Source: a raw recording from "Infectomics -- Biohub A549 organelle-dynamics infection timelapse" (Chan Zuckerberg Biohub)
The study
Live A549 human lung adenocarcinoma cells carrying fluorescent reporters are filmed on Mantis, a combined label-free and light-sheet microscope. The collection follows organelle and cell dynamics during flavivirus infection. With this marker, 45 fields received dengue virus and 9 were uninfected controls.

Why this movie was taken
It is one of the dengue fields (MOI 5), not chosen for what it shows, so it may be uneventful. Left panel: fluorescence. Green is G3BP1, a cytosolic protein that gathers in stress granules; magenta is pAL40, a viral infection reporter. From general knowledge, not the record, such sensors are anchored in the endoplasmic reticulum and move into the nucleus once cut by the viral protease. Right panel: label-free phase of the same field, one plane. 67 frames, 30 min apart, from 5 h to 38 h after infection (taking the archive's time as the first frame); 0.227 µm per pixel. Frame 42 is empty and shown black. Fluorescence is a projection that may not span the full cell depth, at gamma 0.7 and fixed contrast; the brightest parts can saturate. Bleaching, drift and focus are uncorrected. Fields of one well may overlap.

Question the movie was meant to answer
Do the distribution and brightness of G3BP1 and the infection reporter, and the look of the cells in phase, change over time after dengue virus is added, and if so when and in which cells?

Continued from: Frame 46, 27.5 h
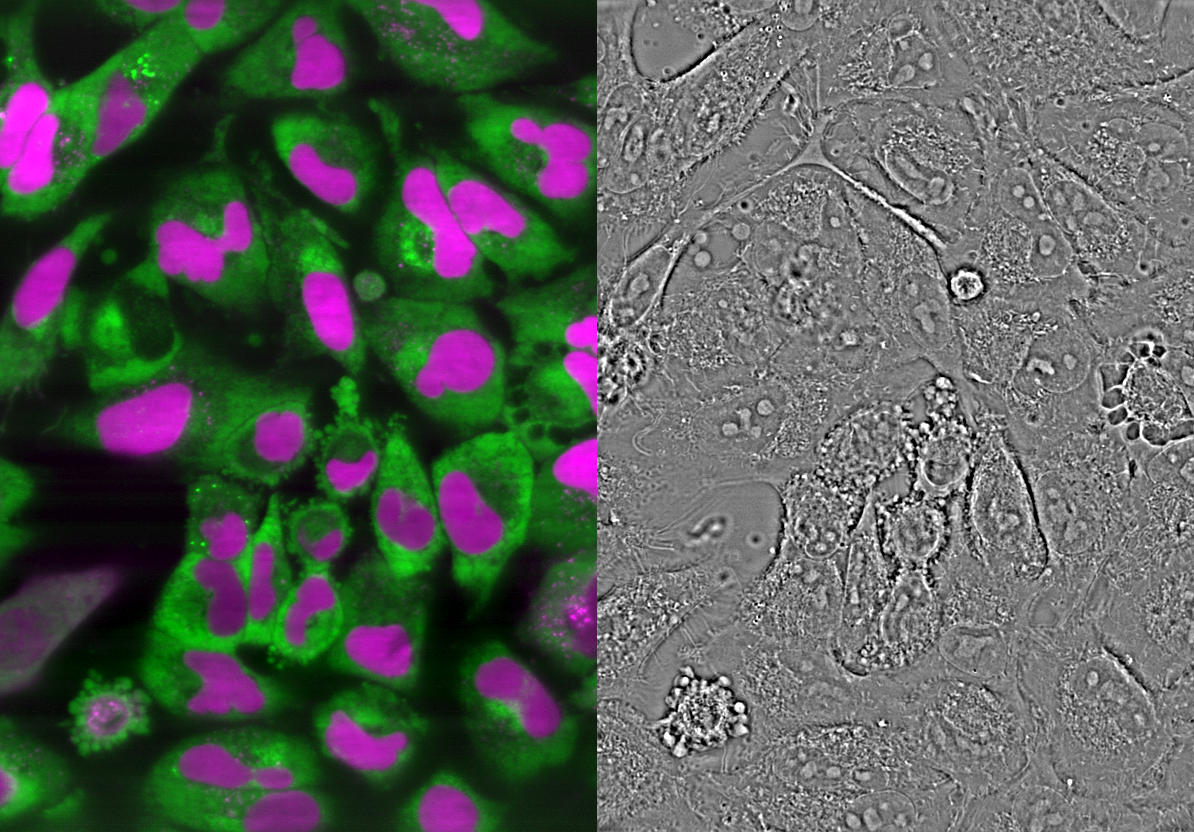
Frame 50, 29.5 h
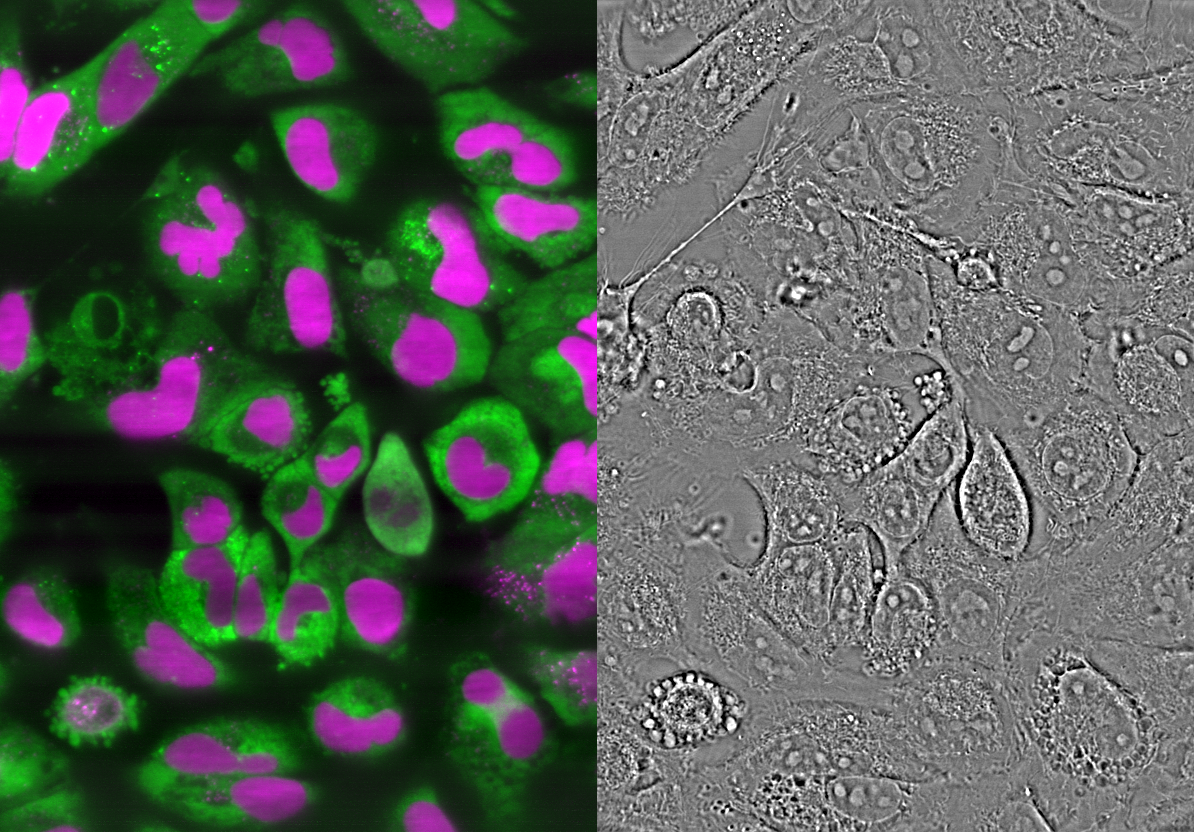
Mitosis best explains the sudden reporter release at the lower left. That cell rounds at the left edge by 28 h and blebs at 28.5 h, and a bright pAL40 nucleus is back in a flattening cell by 29 h, as expected of a daughter. The teardrop cell beside the island has just scattered pAL40 at 29.5 h around a small dark core, with no clear nuclear outline in phase. It too is probably entering mitosis, though rupture remains possible.

The surviving dim sister develops large vacuoles by 28 to 28.5 h, then loses most of its cytosolic G3BP1, leaving a perinuclear ring and ragged remnants. It is badly damaged and may be following its sister. Vacuoles alone are not fatal: the right-edge cell clears similar ones by 29 h and stays filled with G3BP1.

G3BP1 granules multiply in the upper-right infected cell, and fine spots appear in the lobed-nucleus cell. Fine granules also return to the lower-left island cell at 29.5 h, more than five hours after it cleared its first set. Island nuclei stay crescent-shaped around G3BP1-poor zones.

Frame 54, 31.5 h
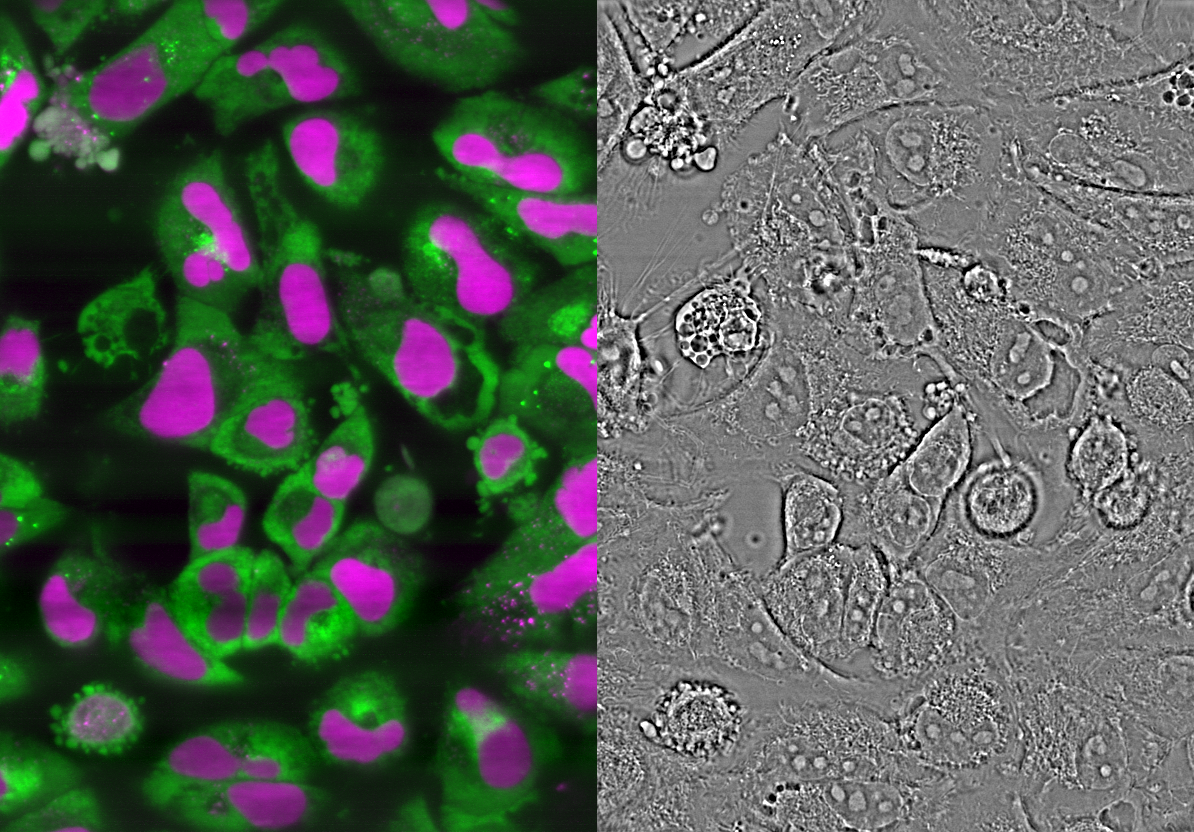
Infected cells now meet different fates: dividing, stalling in mitosis or dying. The teardrop cell rounds by 30 h with a central chromosome plate, confirming mitosis rather than rupture. It is still round at 31.5 h with no clear plate, far slower than earlier divisions, so it may be arrested or have lost chromosome alignment. Its right neighbour rounds at 30 h, shows a plate at 30.5 h and has become two blebbing daughters by 31.5 h, so dengue is not blocking division everywhere.

At the upper left, a cell with a bright pAL40 nucleus collapses by 30.5 h into clustered blebs with mixed reporter, resembling apoptosis and much like the earlier collapse at the right edge.

Right of the gap, an infected cell inflates large G3BP1-free vacuoles from 30.5 h, perhaps fluid uptake or swollen ER. In the lower-left island cell the second set of granules coarsens to 30.5 h and is nearly gone by 31 h, so one cell can assemble and dissolve granules twice. The lobed-nucleus cell gathers its spots beside its nucleus.

The surviving dim sister contracts, still holding G3BP1 between vacuoles.

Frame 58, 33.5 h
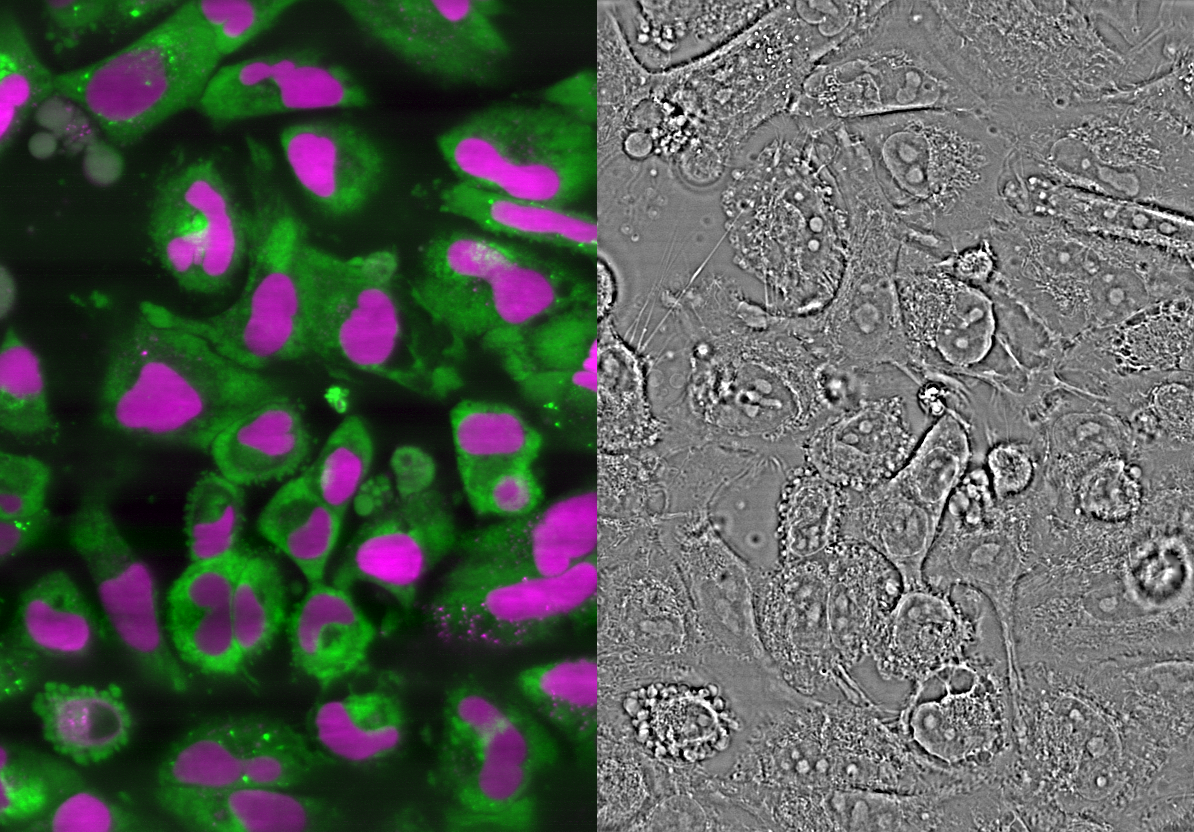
The stalled mitosis breaks up: the former teardrop cell stays round until 33 h without separating chromosomes, then splits by 33.5 h into a smooth rounded body and a cluster of blebs, with no filled nucleus in either. After roughly three hours of arrest this could be a late, uneven exit from mitosis or the start of apoptosis, with infection, chromosome misalignment or both as possible causes. Its neighbour's upper daughter respreads with a filled nucleus, while the lower flattens more slowly around a small, weakly filled one.

The remaining dim sister loses its G3BP1 between 31.5 and 32 h, leaving phase debris. Such abrupt loss points to membrane rupture, so both sisters probably died. By contrast, the infected cell right of the gap shrinks its large vacuoles from 33 h, recovering volume control rather than lysing.

Several island cells with crescent nuclei have beaded margins, perhaps cortical blebbing, but keep their nuclear pAL40, so they are not evidently dying. The upper-right infected cell's G3BP1 granules fade, while the lobed-nucleus cell keeps its cluster.

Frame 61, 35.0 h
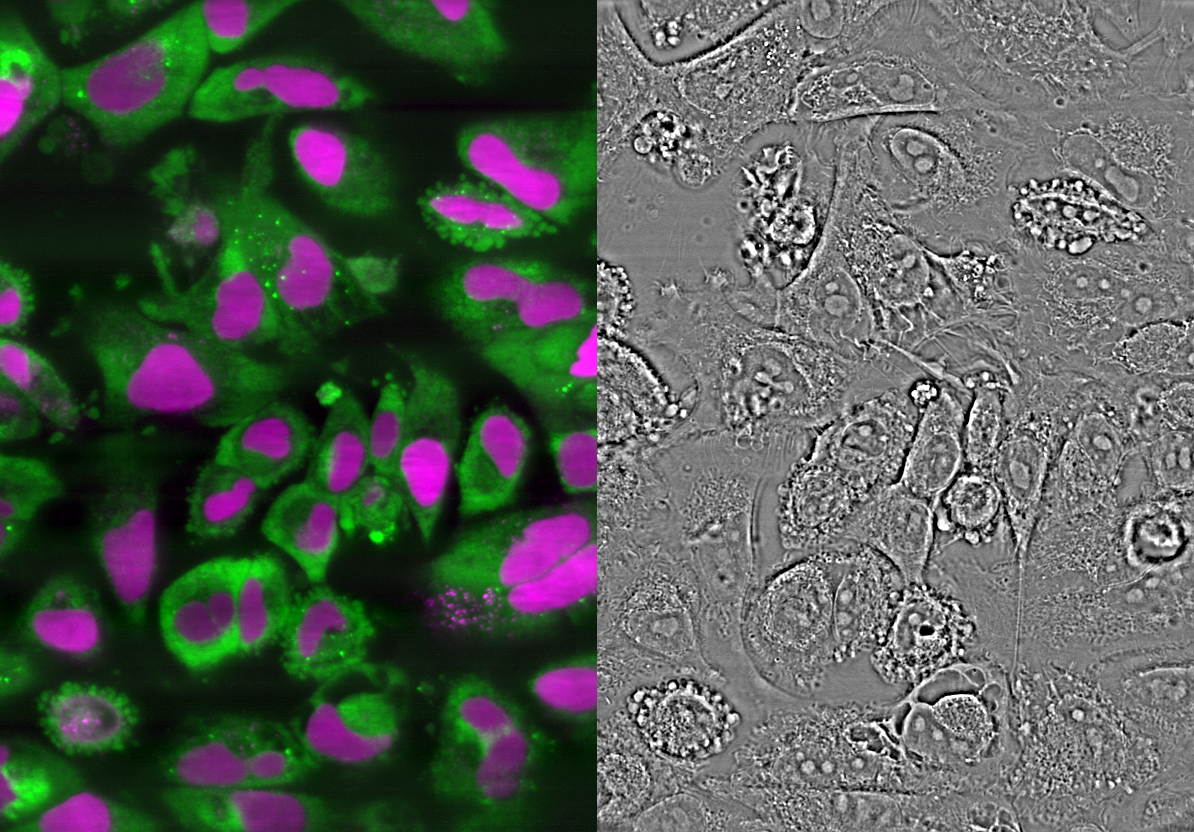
Cell loss continues, but the stalled mitosis ends in delayed exit. By 34 h the former teardrop cell's rounded body has re-formed a small pAL40-containing nucleus, and by 35 h it has lengthened. The bleb cluster is now a small blebbing body with a weak, tiny nucleus, probably a sister that received chromosomes unevenly. The neighbour's slower lower daughter also refills and flattens.

The lobed-nucleus cell dies. Intact at 34 h, it shrinks by 34.5 h into blebs around a compact bright nucleus, then loses most G3BP1 and much pAL40 by 35 h, consistent with apoptosis followed by membrane rupture.

At the upper right, a slender infected cell contracts and blebs from 34 h, with G3BP1 spots around a still-filled nucleus, so it is stressed rather than in mitosis. In the upper-group cell right of the gap, G3BP1 granules become conspicuous at 35 h, a late and asynchronous response.

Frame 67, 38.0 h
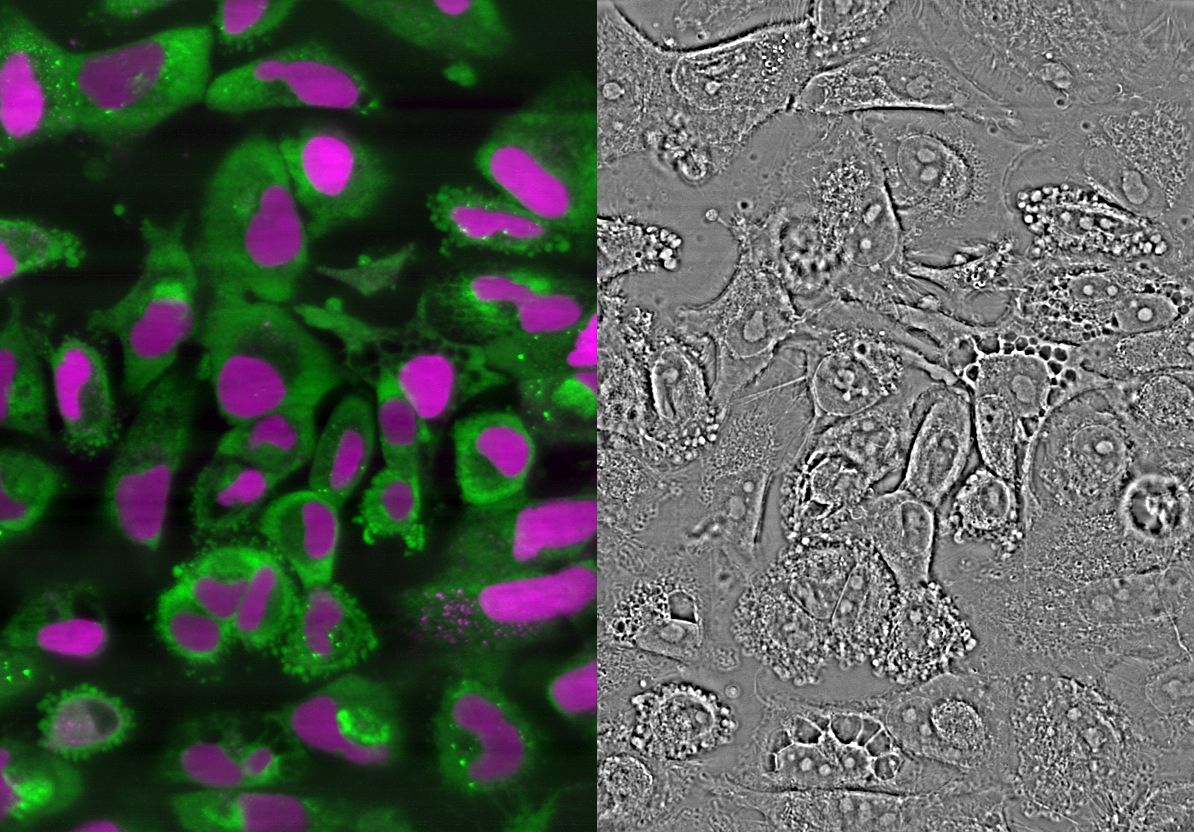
Even this late, infection still permits division. The lower-left island cell, which twice formed and cleared G3BP1 granules, rounds with scattered pAL40 by 35.5 h and has divided by 36.5 h, its blebbing daughters holding filled nuclei. Neither its granules nor a nucleus bent around a G3BP1-poor zone prevented mitosis. The small sister of the delayed mitosis enlarges and refills its nucleus by 36.5 h, although it still blebs.

In the upper-group cell, G3BP1 granules thin after 35.5 h and are nearly gone by 37 h, without rounding, another reversible response. New granules appear elsewhere: around the notched nucleus of the right-hand island cell from 35.5 h and as compact bodies in a lower-right cell at 36.5 h. In one lower cell G3BP1 fills the rounded zone that dents its nucleus. The lobed-nucleus cell's remnants lose their last G3BP1 and pAL40, leaving phase debris, which supports rupture.

Large vacuoles appear in several infected cells, including the bright-nucleus island cell, a lower cell and one at the right. Swollen ER or fluid uptake could explain them; earlier recoveries mean they need not be fatal.

Overall, nuclear pAL40 rises broadly from about 10 h and is still high at 38 h, although it has dimmed since 27 h, partly perhaps through falling illumination or bleaching, whereas granules, vacuoles and deaths occur cell by cell.

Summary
Dengue is translated at the ER, where its protease should cut pAL40 and let the reporter enter the nucleus. G3BP1 reports the cytosolic stress response. At 5 h most nuclei are dark, pAL40 sits in perinuclear puncta and G3BP1 is smooth. Nuclear pAL40 climbs from about 10 h; by 15.5 h just over half the measured nuclei hold at least twice the signal of the cytoplasm around them, and by 22 h nearly all are bright. A similar ER-anchored sensor starts to move at about 8 h and reaches half-maximum at about 14 h in dengue-infected U2OS cells (PMC9640912). Cells keep dividing to at least 36.5 h. Mitosis scatters the reporter, and daughters usually refill their nuclei within 30-60 min; one division stalled for about three hours and still exited.

G3BP1 granules, probably stress granules, first appear at 14.5 h and later form in a minority of cells at different times. They often dissolve without division or death, so translation may recover or viral proteins may disperse them. From about 23 h a few cells collapse or lose their cytosol (clearest at 23.5, 26, 27, 30.5, 32 and 34.5 h), but most survive to 38 h.

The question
Yes for pAL40. Nuclei are mostly dark at 5 h and bright in nearly all cells from 22 h to 38 h, dimming somewhat after 27 h, perhaps partly from illumination or bleaching. Onset differs between cells, and the dim sister pair never fills. In two uninfected fields from another well, no measured nucleus reached twice its surrounding cytoplasm at any sampled time, while a second dengue field rose on a similar schedule, so the change belongs to infection. G3BP1 changes mainly in distribution and only in some cells; the control frames examined showed no such granules, but the second dengue field did. Phase becomes more textured with blebs, vacuoles and debris, more than in the controls. Beaded margins, lobed nuclei and refractile granules occur in controls too and are weak signs. The controls come from one well, and the brightest nuclei can saturate.

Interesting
1. One lower-left island cell forms coarse granules at 19-23.5 h, clears them by 24 h, forms a second set at 29.5-30.5 h, clears that by about 31 h and divides by 36.5 h. Repeated assembly without death suggests translation switches off and on in an infected cell. The sequence is clear, the cause is not; a translation reporter or phospho-eIF2α readout in the same cells would test it.

2. Crescent nuclei bend around rounded juxtanuclear zones, seen in small island daughters from about 21 h. Concave nuclei overall do not become more frequent from 12.5 to 38 h, and controls have lobed ones. The zones are often G3BP1-poor, though one lower cell fills with G3BP1 there. They could be perinuclear replication compartments, as described for flaviviruses (PMC10754076), or vacuoles. ER, dsRNA and NS3 staining would test it.

3. The dim sisters, born at 13 h, both form granules by 26 h and probably die at 27 and 32 h, with nuclei always dark. Reporter-poor cells with dark nuclei in the second dengue field also form large granules by 23.5 h, so such cells may be infected but unable to show it. Viral RNA staining would test it.

4. Some unrounded cells spill nuclear pAL40 into the cytoplasm and recover it within an hour (15.5 and 20.5 h), suggesting envelope rupture during squeezing. My confidence is moderate, since a similar release at 27.5 h led into mitosis. A cGAS or independent NLS reporter would test it.

